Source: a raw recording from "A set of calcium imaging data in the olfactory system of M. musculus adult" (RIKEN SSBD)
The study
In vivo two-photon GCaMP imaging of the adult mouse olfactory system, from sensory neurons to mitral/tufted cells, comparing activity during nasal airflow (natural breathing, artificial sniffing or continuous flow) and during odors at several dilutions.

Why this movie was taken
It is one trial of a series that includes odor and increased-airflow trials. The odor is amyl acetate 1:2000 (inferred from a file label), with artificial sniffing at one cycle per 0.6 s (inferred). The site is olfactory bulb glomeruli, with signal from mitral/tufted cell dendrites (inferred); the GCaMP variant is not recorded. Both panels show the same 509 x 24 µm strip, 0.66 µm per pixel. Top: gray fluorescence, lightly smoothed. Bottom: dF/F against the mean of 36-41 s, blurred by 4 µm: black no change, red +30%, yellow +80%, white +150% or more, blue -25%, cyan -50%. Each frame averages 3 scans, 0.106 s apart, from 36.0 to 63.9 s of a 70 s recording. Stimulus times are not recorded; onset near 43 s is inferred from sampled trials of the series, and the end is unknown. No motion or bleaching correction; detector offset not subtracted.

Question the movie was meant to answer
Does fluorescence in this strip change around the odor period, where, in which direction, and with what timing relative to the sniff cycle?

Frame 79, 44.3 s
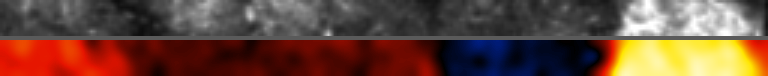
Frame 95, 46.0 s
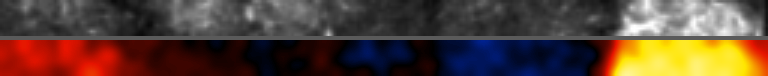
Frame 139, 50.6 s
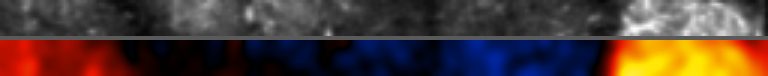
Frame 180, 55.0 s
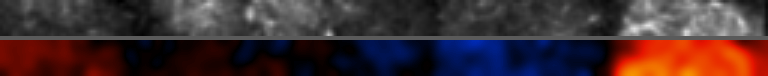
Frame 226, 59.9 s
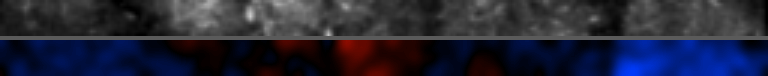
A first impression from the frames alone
Suppression builds late, as neighbouring excitation is already falling, and is replaced by a rebound within about one sniff of offset. Seen: during the first two odor sniffs, when the outer neighbour is at its maximum (about 120-140%), this glomerulus still returns to baseline. From about 46 s its mean stays 8-10% low with its swings about halved. By 55.5 s it is above baseline, with crests of 12-14% to 58.5 s. Established: lateral inhibition in the bulb is expected to act within a sniff. Inference: suppression that grows while the excited glomeruli adapt does not simply follow their total activity. A slow process such as GABA-B presynaptic inhibition of sensory axons, receptor antagonism or reduced mechanosensory drive in the epithelium would fit better, and the rebound suggests release from it. Its crests were already declining before odor, so the onset is less secure than the offset.

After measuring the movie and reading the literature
Odor suppression partly hidden at first by haze
In one odor trial, one airflow-paced glomerulus dims during the odor and recovers within about one sniff of its end; more than half of the dimming appears to be in place by the second to fourth sniff, and it probably looks later because a diffuse glow from brighter surroundings covers it.

Limits first: this is one glomerulus in one odor trial. There is no odor repeat, blank or airflow record, and the cause of the suppression is untested.

The glomerulus brightens with every artificial sniff. In the companion trial more airflow drives it to about +95%, so it is flow-sensitive. During amyl acetate it goes the other way: all 8 time blocks from 45.6 s lie 8-11% low on the movie's scale, swing roughly halves, and both recover at odor end. The recovery is quick, about one sniff after the outer glomerulus' last strong crest. The 'rebound' is weak: the whole glomerulus is no brighter than at the start of the clip (contrast 1.08 against 1.07), and a similar early decline occurs in the airflow trial, so the baseline contains drift.

The late build-up is the main question. The raw trace drops near 45.7 s. In the preceding sniffs, dark gaps and a quiet distant region brighten by up to 20% of this glomerulus' baseline, then fade as the dip appears. I measured how strongly the glomerulus' own fine texture stands out, which smooth haze barely alters: injected haze, gradients and foreign texture changed it by at most about 4%. It falls from 0.91 to 0.77 by sniff two, against 0.66-0.69 late. Sniffs 2-4 reach 61% of the final drop (47-73%), 80% in the half farther from the bright neighbour and 51% in the nearer half. The sniff swing, a separate measure, gives 66% and 54%.

Two results count against a simple masking story. The drop keeps deepening after sniff four, so 20-50% is later. And texture contrast also falls in a neighbouring region whose mean hardly changes, in both movies (1.15 to 0.80-0.93, and 0.97 to 0.77-0.81). That may be hidden suppression there or an error of the measure, so I put masking as the main cause of the delay at 65%.

The first reader's argument for a slow process is therefore weakened, not removed. Suppression does hold while the outer glomerulus adapts by half. Lateral inhibition, receptor-level suppression and presynaptic inhibition all remain possible (inference). Lateral motion and bleaching are unlikely; an airflow change is not excluded.

Odor suppression of mitral/tufted glomeruli is known; the nearest paper I opened is PMC11908152. Only the single-trial timing, and the warning that uncorrected haze can delay apparent suppression by seconds, is left as new. The probable source paper was not read. Next: repeated odor and blank trials with surround subtraction, then sensory-axon imaging.

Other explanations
1. Genuine slow build-up (GABA-B presynaptic inhibition, slow receptor process). For: whole-glomerulus fraction by sniffs 2-4 is 0.61, not 1; swing 25-26 -> 18-20 -> 14-15%. Against: far half 0.74 in sniff 1 and 80% by sniffs 2-4. About 30% as the main account of the late onset. Deciding test (blockers, axon imaging) cannot be run here.
2. Brief true excitation of this glomerulus offsetting suppression. For: neighbours N and M have an in-focus transient in the first two sniffs (N 1.24), near half at 0.96 in sniff 1. Against: far half shows none. May contribute in the near half; 15-20%, overlapping with masking.
3. Peripheral suppression (receptor antagonism or inverse agonism, reduced mechanosensory drive). Fits a flow-driven glomerulus and fast recovery; untested; about 30% as cause of the dip.
4. Airflow fell during odor. Against: left and outer glomeruli keep strong swings at 0.6 s. For: N's swing fell too (about 15 to 5). No flow record; about 15%.
5. Motion, focus or bleaching. Against: tiny shifts, reversal at offset, opposite sign with airflow; below 5%. Slow axial focus change was not measured directly.
6. Spontaneous drift. Both trials fall from about +6 to -7% over 37-40 s; it can explain part of the pre-odor decline and of the rebound, not easily the recovery at offset. 10%; a blank trial is the missing test.

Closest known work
Nearest opened: PMC11908152 (passages). Mitral/tufted glomeruli in awake mice, subsets suppressed by odor, with more suppression as excitation grows. Same: odor suppression of glomeruli alongside excited ones. Differs: concentration series; the passages read do not resolve onset sniff by sniff. Left as new: only the single-trial timing and the haze masking.
PMC6597857 (passages): artificial inhalation, single mitral/tufted cells; suppression rare and its detection dependent on a baseline that fluctuates within a trial. Differs: cells, 0.25 Hz.
PMC13116878 (passages): basal glomerular activity is partly airflow-driven and allows graded decreases to odor. Differs: Twitch-2B, long time scale.
PMC7335155 (passages): antagonism in sensory axons and cell bodies, with GABA-B named as an alternative at terminals. Differs: mixtures.
PMC3610170 (passages): odor-related activity, including apparent offset responses, must be read against sniffing. Differs: free breathing, GCaMP2.
Economo 2016 seen only as a citation; work on sensory neuron inhibition by the Imai group is a lead from memory, not found.

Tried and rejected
Regressing the glomerulus on an odor step plus proxies raised R2 from 0.68 to 0.79-0.83 (outer or N, far half); proxies overlap, so not relied on. Contrast with polynomial background was repeated with high-pass texture at three scales, simulation and injections. The simulation used spatially flat haze, and its early means (0.84-0.98) match the data only roughly. Suppression against outer activity over 18 sniffs gave r=0.47: contrast falls as the neighbour's activity falls, in the direction the first reader described, but the points are autocorrelated and this does not separate mechanisms.
Could processing have produced it? The dF/F baseline (36-41 s) includes a decline, so the size of the dip and rebound depends on it. Averaging 3 scans (0.106 s) and one-sniff means blur onset by up to about a sniff. The 28 s excerpt hides earlier baseline. Gamma, 8-bit scale and black level change percentages, not sign or offset timing. Lack of background subtraction is the likely source of much of the apparent delay. Blur of 4 um and side spill affect mainly the near half.

